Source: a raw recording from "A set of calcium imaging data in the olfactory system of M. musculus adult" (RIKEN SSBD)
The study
In vivo two-photon calcium imaging at several stages of the adult mouse olfactory system, comparing activity during nasal airflow and during odors at several dilutions.

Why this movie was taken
It is one trial of a concentration series with amyl acetate, ethyl hexanoate and no-odor blanks. The mouse is tracheotomized, with artificial sniffing at one cycle per 0.6 s (inferred). Mitral/tufted cells of the olfactory bulb, probably their dendrites in glomeruli (inferred), express GCaMP3, which brightens when calcium rises. Odor: amyl acetate 1:900 (inferred from the file label). Stimulus times are not recorded; onset at about 55 s is inferred from signals in sampled trials of the series, and the end is unknown. Both panels show the same 509 x 24 µm strip, 0.66 µm per pixel. Top: fluorescence in gray, fixed contrast, lightly smoothed. Bottom: dF/F against the mean of 48-53 s, 4 µm blur: black no change, red +30%, yellow +80%, white +150% or more, blue -25%, cyan -50%. There are 207 frames, 0.106 s apart, each the mean of 3 scans, covering 48.0 to 69.8 s of a 73 s recording. Motion and bleaching are not corrected and detector offset is not subtracted. The strip shows only a thin slice of the tissue.

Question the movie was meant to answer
Does fluorescence change around the time of the odor, and if so where in the strip, in which direction and with what time course?

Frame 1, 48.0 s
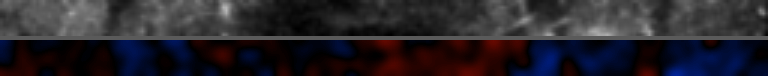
Mitral and tufted cells are the output neurons of the olfactory bulb. Each normally sends one apical dendrite into a single glomerulus, where axons of sensory neurons sharing one odorant receptor release glutamate onto its tuft. Periglomerular and short-axon cells shape this input, and granule cells inhibit the lateral dendrites deeper down. Depolarization and spiking let calcium into the dendrites, and GCaMP3 brightens, lagging and smoothing the electrical activity. Because the tracheotomy separates breathing from nasal airflow, the artificial sniff sets when air, and later amyl acetate, reaches the receptors. The trial asks which glomerular outputs this dilution excites, which it suppresses, and for how long.

The GCaMP3-bearing neuropil lies in several brighter patches, roughly 50-80 µm across and so plausibly glomeruli, separated by dimmer tissue; thin bright processes beside one patch are probably dendrites. The cells appear to be at baseline, about 7 s before the inferred odor onset. Calcium signal differs only weakly from its reference, slightly high in the dim central stretch and slightly low in parts of the patches beside it. These could be spontaneous or airflow-driven fluctuations, but small tissue movement or noise over dim tissue would look alike, so one frame cannot show a response.

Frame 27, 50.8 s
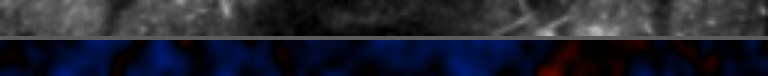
The mitral and tufted cells are at baseline but not silent: their calcium rises and falls about every 0.6 s, the period of the artificial sniff. GCaMP3 in the glomerular patches swings by roughly 10-15% from trough to peak, low near 48.4, 49.0 and 49.6 s and high near 48.7, 49.4 and 50.0 s, with no lasting rise or fall. The patch beside the thin processes peaks slightly later than the others. The dim central stretch follows more weakly, so its elevation at 48.0 s belonged to this rhythm.

Airflow probably drives it, because in other work artificial sniffing without odor activates receptor axons in about half of glomeruli, in part through mechanosensitivity (PMC13116878). Movement is a poor explanation: the tissue shifts by only about 0.2 µm at the sniff frequency, and a no-odor blank with almost no movement keeps the same rhythm. Out-of-focus light may carry some of it into the dim tissue. An odor response must exceed, outlast or alter this airflow rhythm.

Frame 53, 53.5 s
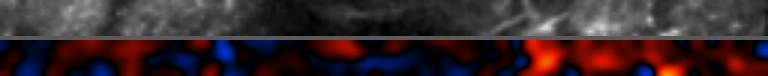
The bulb shifted by about 5 µm along the short side of the strip at about 53 s; a mitral/tufted odor response is the weaker reading. Between 52.6 and 53.1 s the thin processes and the bright body beside them change position together, and a bright structure beside the neighbouring patch comes in from the strip's edge. The strongest apparent rises, roughly 40-65%, sit on these structures, with small falls next to them and on a bright process in a distant patch. Such pairing is what displaced neuropil gives, and most of the new arrangement still holds at 53.5 s.

The patch beside the thin processes also brightens diffusely, to about 15% at 52.4 s after a dip at 52.1 s, then falls and rises again by 53.5 s. The sniff rhythm continues beneath the shift in the other patches, so airflow-driven calcium probably contributes to this diffuse change. An odor response should instead fill a glomerular patch without its dendrites moving.

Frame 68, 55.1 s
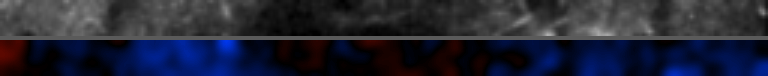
The bulb tissue has moved back, and the mitral and tufted cells still run on the airflow rhythm, with no clear odor response yet. The body beside the thin processes returns in steps between 53.7 and 54.6 s, and its strong apparent rise fades with it. The rise-and-fall pair beside the neighbouring patch also disappears by 54.6 s. This reversal confirms movement as the source of the sharp paired changes.

That patch's diffuse brightening fades mostly between 53.7 and 54.0 s, while the pair is still visible. The drop falls at a low phase of the sniff rhythm, so clearing calcium could explain it, although a partial return in depth may add to it.

The glomerular patches then rise together near 54.8 s and dip near 55.1 s, one more sniff cycle of about the usual size. Only the extreme end of the strip departs from it, turning slightly up at 55.1 s as the others fall. If odor begins near 55 s, delivery, the next sniff, receptor transduction and GCaMP3's rise would all delay a visible response.

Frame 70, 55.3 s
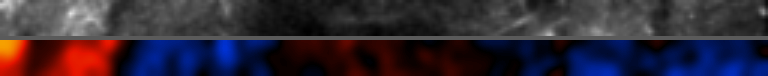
Mitral/tufted dendrites at one end of the strip are now taking up calcium, the first change that looks like a stimulus response. Between 55.1 and 55.3 s GCaMP3 rises to an average of about 40% at the extreme end, over 60% in its hottest part, and to 25-30% in the inner part of the same bright territory. The tissue between them rises by only about 10%, so these may be two glomeruli. Movement is a poor explanation: the signal fills neuropil without a paired fall and stops at the patch's dark border, while dendrites elsewhere hold their places.

Probably receptor axons are releasing glutamate onto these tufts. The extreme end is the better odor candidate, because in a no-odor blank it rises by only about 5-10%, whereas the inner part rises about as much as here. A change in airflow or residual odor could therefore drive part of the inner response.

The adjoining and distant patches miss the airflow-driven rise due at this sniff and stay about 10% low, an early hint of suppression; in the blank the adjoining patch does not dip.

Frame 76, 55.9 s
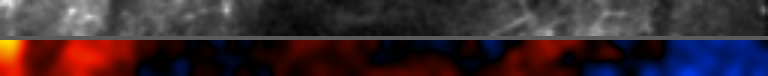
The mitral/tufted dendrites at the active end keep their calcium raised and take up a second pulse, which strengthens the odor reading. GCaMP3 sags in both zones by 55.5 s, to about 30% on average at the extreme end and 15% in the inner part. It climbs again to about 53% and 29% at 55.8 s, then begins to ease. The two peaks are about 0.5 s apart, close to the 0.6 s artificial sniff, so each inhalation probably renews glutamate release before GCaMP3 has decayed. Two pulses alone cannot establish that rhythm.

The adjoining patch returns from about 10% low to baseline, so any suppression there was brief. The distant patch keeps sinking, to about 13% low, and its airflow rhythm disappears. The patch beside the thin processes also loses its rhythm, and a branched process stands out there as small bodies in the distant patch fade. The same picture appears during this odor in a second trial, so a chance focal shift is unlikely; airflow-driven calcium is probably being suppressed in the surrounding neuropil, through local inhibition or weaker receptor drive.

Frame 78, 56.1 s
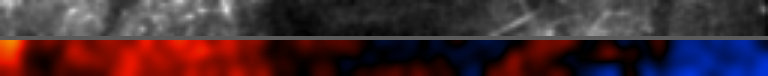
A second glomerular patch joins in: mitral/tufted dendrites in the patch adjoining the active end begin taking up calcium. GCaMP3 there is near baseline at 55.9 s, averages about 10% at 56.0 s and 20-25% across most of the patch at 56.1 s. Its small bright bodies and the bright process at its far edge brighten roughly in place, so calcium entry explains this better than movement, although some spread into its borders may be out-of-focus light.

The first territory meanwhile sags, to about 33% at the extreme end and 16% in the inner part. This opposite direction argues against a shared brightness change and suggests separate glomerular inputs. The new patch lags the first rise by about 0.9 s, more than one sniff. Low receptor sensitivity is a poor reason, because the patch responds at least as promptly in a trial ninefold more dilute; slower excitation through local circuits, or its brief early suppression, is likelier. In other work mitral cells commonly start later than tufted cells, often after 0.5-2 s (PMC4219419).

The distant patch stays about 13% low without its sniff rhythm.

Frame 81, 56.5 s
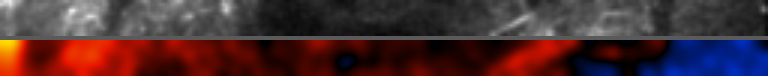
The mitral/tufted dendrites at the active end take up a third calcium pulse, while those in the adjoining patch lose nearly half of the calcium they had just gained. GCaMP3 at the extreme end climbs from about 33% to 52% by 56.4 s, and the inner part follows from 16% to 31%. Three peaks about 0.5-0.6 s apart fit glutamate release renewed by each artificial sniff, on a maintained elevation.

The adjoining patch peaks near 24% at 56.3 s, then falls to about 13% by 56.5 s. It is probably responding at a different sniff phase, as glomeruli do in other work on inhalation-linked glutamate (PMC8059884), or inhibition is cutting its response short. The bulb holds nearly still, so movement is a weak explanation.

A rise strengthens along the thin process, to about 17%. The same oblique process brightens during this odor in a second trial, so calcium entry into a dendrite is likely, although residual displacement may shape its edges. The distant patch stays about 13% low and flat, which fits suppression of its airflow-driven activity better than a passing focal change.

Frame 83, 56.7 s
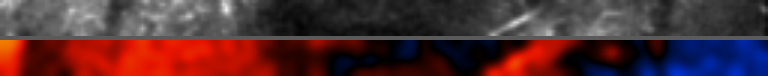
The mitral/tufted dendrites in the adjoining patch take up calcium again, which strengthens the case that this second glomerular patch really is recruited. GCaMP3 there goes from about 13-15% at 56.5-56.6 s to nearly 30% across almost the whole patch at 56.7 s, while its small bright bodies stay roughly in place. This second rise begins about 0.6 s after the first, matching the artificial sniff, and it exceeds any airflow-driven rise in this patch before the odor.

The extreme end meanwhile sags from about 50% to 37%, and the inner part from 32% to 23%. The two territories again move in opposite directions, so they probably peak at different sniff phases, through different receptor latencies, slower local excitation or inhibition.

The thin process sharpens as its rise extends along it to about 20%, with a hotter core; dendritic calcium is now the likelier cause, because the bulb barely moves. The distant patch stays about 13% low without pulsing.

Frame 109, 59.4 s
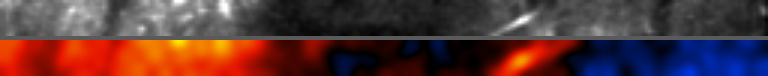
The mitral/tufted dendrites in the adjoining patch build a larger calcium response sniff by sniff, while the extreme end weakens. GCaMP3 in the adjoining patch peaks at about 41, 56, 58, 65 and 67% at successive sniffs from 56.8 to 59.2 s, and its troughs climb from about 27% to 45%. Each sniff therefore adds calcium before the last has cleared, although growing local excitation could also contribute. Its small bright bodies brighten in place, so recruitment is well supported.

The extreme end pulses too, but its peaks shrink from about 55% at 57.5 s to 35% at 59.4 s, while the inner part's hold near 30-35%. Receptor adaptation or inhibition could cause this decline. The adjoining patch consistently peaks about 0.4 s after the extreme end, although before the odor the two patches peaked nearly together, so the odor has moved its calcium peak by about half a sniff.

The thin process reaches about 40%, with a core near 80%, then eases. The distant patch stays 13% low and rhythmless, so suppression of its airflow-driven activity is the likeliest reading.

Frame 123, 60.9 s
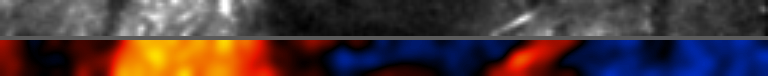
The mitral/tufted dendrites at the active end keep losing calcium, while those in the adjoining patch hold theirs. In the inner part GCaMP3 falls from about 33% at 59.4 s to sniff peaks of about 21% at 59.9 s and 17% at 60.6 s. At the extreme end the peaks stay near 33-36%, with troughs falling to about 14% by 60.9 s.

The adjoining patch swings each sniff between about 40-45% and 66-67%, high at 59.7 and 60.4 s when the extreme end is low. The opposite phases thus persist, fitting sniff-locked input with different latencies; sniff-coupled movement is far too small to produce swings of this size. Its sustained response argues against odor removal ending the first territory's; receptor adaptation or local inhibition is more likely there.

The thin process eases from about 29% to 19% without shifting, as calcium clearance would produce. The distant patch stays about 13% low and the patch beside the thin processes about 7% low, both without their airflow rhythm. Slight lowering in dim tissue cannot explain that loss, so odor-evoked suppression is supported, through inhibition or through reduced receptor drive.

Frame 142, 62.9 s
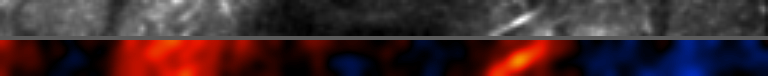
The mitral/tufted dendrites in the adjoining patch reach their strongest calcium response and then lose much of it, probably because odor is leaving the nose. GCaMP3 there rises from about 48% at 61.2 s to 72% at 61.5 s, then stays near 65% until 62.2 s, filling in the trough due near 61.8 s. It falls to 56% at 62.3 s, 34% at 62.6 s and 23% at 62.9 s, below its recent troughs. Several small bright bodies dim in place, so calcium clearance explains this better than movement. The extreme end's sniff pulses shrink to about 15%, and the inner part nears baseline.

The distant patch recovers as this happens. From 61.2 s it climbs from 13% low toward baseline, and its airflow rhythm returns, with highs near 61.9 and 62.5 s; the patch beside the thin processes follows from 61.9 s. Small bodies reappear in the distant patch as its calcium returns. Release from suppression on one side and failing excitation on the other fit a stimulus ending near 61-61.5 s, although adaptation could contribute to the fall. The thin process stays near 25-30%, not following it.

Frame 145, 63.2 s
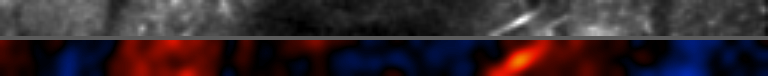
The mitral/tufted dendrites in the adjoining patch keep clearing calcium without a rebound, which favours a real end to their strong drive over a deep trough. GCaMP3 there falls from about 23% at 62.9 s to 11% by 63.1 s, then levels off while its small bright bodies stay roughly in place. Nearly two sniffs have passed since the plateau ended near 62.2 s, and the signal has roughly halved every 0.4 s, a plausible pace for pumps and buffers clearing calcium with GCaMP3 unloading behind them. Some weak input may remain.

The extreme end also fades toward baseline and no longer pulses strongly in opposite phase. With both territories weak together, odor removal is the likeliest cause.

The thin process stays near 25-30%, so it does not share this decay. The patch beside it turns from about 4% low to 8% high at 63.1 s, a sniff-timed rise. Its neuropil regains the pattern it had before the odor as small bodies flicker in the distant patch, so airflow-driven activity is probably returning in both.

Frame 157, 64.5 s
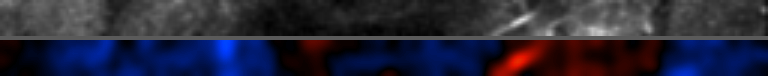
The mitral/tufted dendrites in the adjoining patch finish clearing their odor-evoked calcium and slip below baseline, so the strong response there has ended. GCaMP3 drops from about 11% at 63.2 s to near zero by 63.7-63.8 s, then to about 10% low by 64.5 s. More than three sniffs have passed without a rebound, and the patch's airflow rhythm is nearly gone.

The bright process at its far edge reaches almost 20% low and its small bodies dim, but their arrangement is preserved and the bulb does not shift at this moment. The same undershoot follows excitation of this patch in two more dilute trials and is absent from the blank, so bleaching and a chance focal change are poor explanations. Inhibition or hyperpolarization after the odor, or weakened receptor drive, probably holds calcium down. The inner part of the first territory ends similarly low, while the extreme end flickers within about 10% of baseline.

The thin process eases from about 25% to 15%, in place, much later than the glomerular decay. The patch beside it pulses weakly, near 7% at 63.8 and 64.4 s, and the distant patch stays slightly low with its rhythm.

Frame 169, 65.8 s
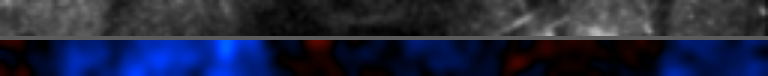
The mitral/tufted dendrites in the adjoining patch sink further below baseline after their odor response. GCaMP3 there goes from about 10% low to 19% low by 65.8 s, and its airflow rhythm stays nearly flat, while the extreme end only flickers around baseline. The dim central stretch wavers near zero, so bleaching across the whole strip is a poor explanation. The far-edge process is faint but in place, as expected if calcium has dropped within the same neuropil. Inhibition, hyperpolarization or depressed receptor drive could each silence the tufts.

The patch beside the thin processes brightens diffusely to about 15% at 65.0 s, eases, rises again to 13% at 65.5 s and is near baseline by 65.8 s. The spacing matches one sniff, so airflow-driven input is the likeliest cause. The distant patch rises weakly at nearly the same moments, as it did before the odor, so both have regained their airflow rhythm. The thin process fades from about 15% to near baseline, with sniff-timed swings, as its remaining calcium clears.

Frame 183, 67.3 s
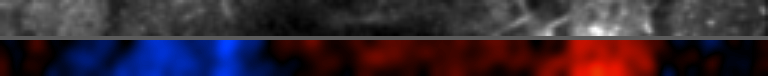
The mitral/tufted dendrites in the patch beside the thin processes take up calcium in brief, growing pulses, while the adjoining patch stays suppressed. GCaMP3 peaks at about 14% at 66.2 s and 20% at 66.7 s, falling to about 2-4% between, and reaches 24% at 67.3 s. These peaks, about 0.6 s apart, follow similar ones at 65.0 and 65.5 s, so sniff-driven input is well supported. The signal fills the patch up to its dark border, and its bright body brightens in place. Receptor axons responding to airflow could drive this, with the tufts more excitable after the odor than before it.

The falls are no faster than the calcium clearance seen in the adjoining patch, and movement at the sniff frequency is negligible. The dim central stretch and distant patch rise slightly at nearly the same phase, as they did at baseline.

The adjoining patch remains about 15-20% low, lowest around its faint far-edge process, with almost no pulsing. The thin process settles to small sniff-timed swings near baseline.

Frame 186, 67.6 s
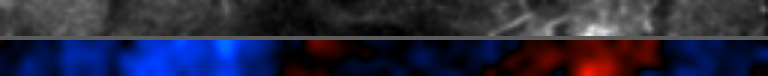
The mitral/tufted dendrites in the patch beside the thin processes complete another brief calcium pulse. GCaMP3 there climbs from about 24% at 67.3 s to a peak of 27% at 67.4 s, close to 40% around the bright body. It then falls to about 12% by 67.6 s, leaving roughly 25% at that body. The peak comes about 0.7 s after the one at 66.7 s, compatible with sniff-driven glutamate release, and the body brightens and dims nearly in place.

The dim central stretch, the inner part of the first territory and the distant patch all drop by about 5-7% together. This common swing is the airflow rhythm that ran through the strip before the odor, and it needs no focal shift; some of it may be out-of-focus light. The pulse beside the thin processes is much larger, so its dendrites are probably answering each sniff more strongly than at baseline.

The adjoining patch sinks with them only slightly, to about 21% low, so its tufts remain largely unresponsive to airflow.

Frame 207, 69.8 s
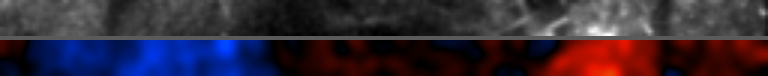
The mitral/tufted dendrites in the patch beside the thin processes keep taking up calcium at every sniff, more strongly than before the odor. GCaMP3 there peaks at about 31% at 68.0 s, 21% at 68.5 s and 33% at 69.2 s, with the bright body higher, and is near 24% at 69.8 s. It falls to about 6-10% between peaks, so the calcium largely clears each time, from a level slightly above its original troughs. The weaker pulse at 68.5 s shows that successive sniffs are not equally effective.

The dim central stretch and distant patch rise by about 5-8% at similar times, but that is near their baseline swing, so the enlarged pulses are local. Similar but weaker pulsing follows this odor in a trial ninefold more dilute, which favours a rebound, perhaps because suppression has lifted or receptor drive has recovered.

The adjoining patch remains about 14-21% low with little pulsing, more than 5 s after its undershoot began. Its odor-period excitation and its lasting suppression are both well supported; whether the tufts are inhibited or receive less glutamate remains unresolved as the movie ends.

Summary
Mitral and tufted cells receive glutamate from receptor axons in glomeruli, and GCaMP3 reports the resulting dendritic calcium with a lag. Before the odor their calcium swung by 10-15% with each 0.6 s artificial sniff, probably driven by airflow; the bulb also shifted by about 5 µm near 53 s and returned. Dendrites at one end of the strip began taking up calcium at 55.1-55.2 s and pulsed with the sniffs, averaging up to 55% at the extreme end. The adjoining patch dipped briefly, joined at 56.0-56.1 s and built to about 70% by 61.5 s, peaking about 0.4 s after the extreme end, whose response shrank. The distant patch and the patch beside the thin processes lost their airflow rhythm, and the distant patch sat about 13% low. From 61.2 s this suppression lifted, and the adjoining patch cleared its calcium after 62.2 s, reaching baseline by about 63.8 s and 15-20% below it from 65 s, with almost no rhythm. A thin process stayed raised until about 65.5 s. The patch beside it then pulsed at every sniff, to about 30%.

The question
Largely answered. Fluorescence rises around the inferred odor time in two neighbouring territories at one end of the strip. The first (55.3 s frame) starts at 55.1-55.2 s, peaks within 2.5 s and mostly fades by 62 s. The second starts about 0.9 s later, is strong at 59.4 s, peaks near 61.5 s and ends by about 63.8 s. Fluorescence falls in the distant patch from 55.2 to about 61.2 s, and in the adjoining patch after the odor (64.5 and 69.8 s frames). Both excitations at the extreme end and adjoining patch, and both suppressions, recur in two weaker amyl acetate trials. In the blank the excitations and the later undershoot are weak or absent, and the distant patch dips less and keeps its rhythm. The inner part of the first territory also rises in the blank, so its early response may include a change in airflow or residual odor. Recovery of the distant patch suggests the stimulus ended near 61-61.5 s, but no valve record confirms it.

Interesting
1. The odor shifts the adjoining patch's calcium peak by about half a sniff, so it alternates with the extreme end (56.1, 56.7 and 60.4 s). The same lag appears at both weaker dilutions and the shift is absent from the blank, so I am fairly confident in it, but not in its cause. Receptor latency, slow local excitation or inhibition could produce it. Recording airflow and imaging receptor axons, then blocking GABA receptors, would separate these.

2. The distant patch loses its airflow-driven rhythm while the odor is present. Lateral inhibition could cause this, but in other work suppressed mitral/tufted calcium nearly always accompanies reduced glutamate (PMC8059884), and odor components can antagonize receptors (PMC7335155). Confidence that activity is suppressed is high; the mechanism is open. Imaging glutamate and receptor axons in this patch would test it.

3. After the odor the excited patch stays low while the patch beside the thin processes pulses more strongly than before (65.0-69.8 s). Depressed receptor drive or lasting inhibition could hold the first down, and release from suppression could boost the second. Confidence is moderate, since the size of the rebound varies between trials. Longer recordings with paused airflow would test both.

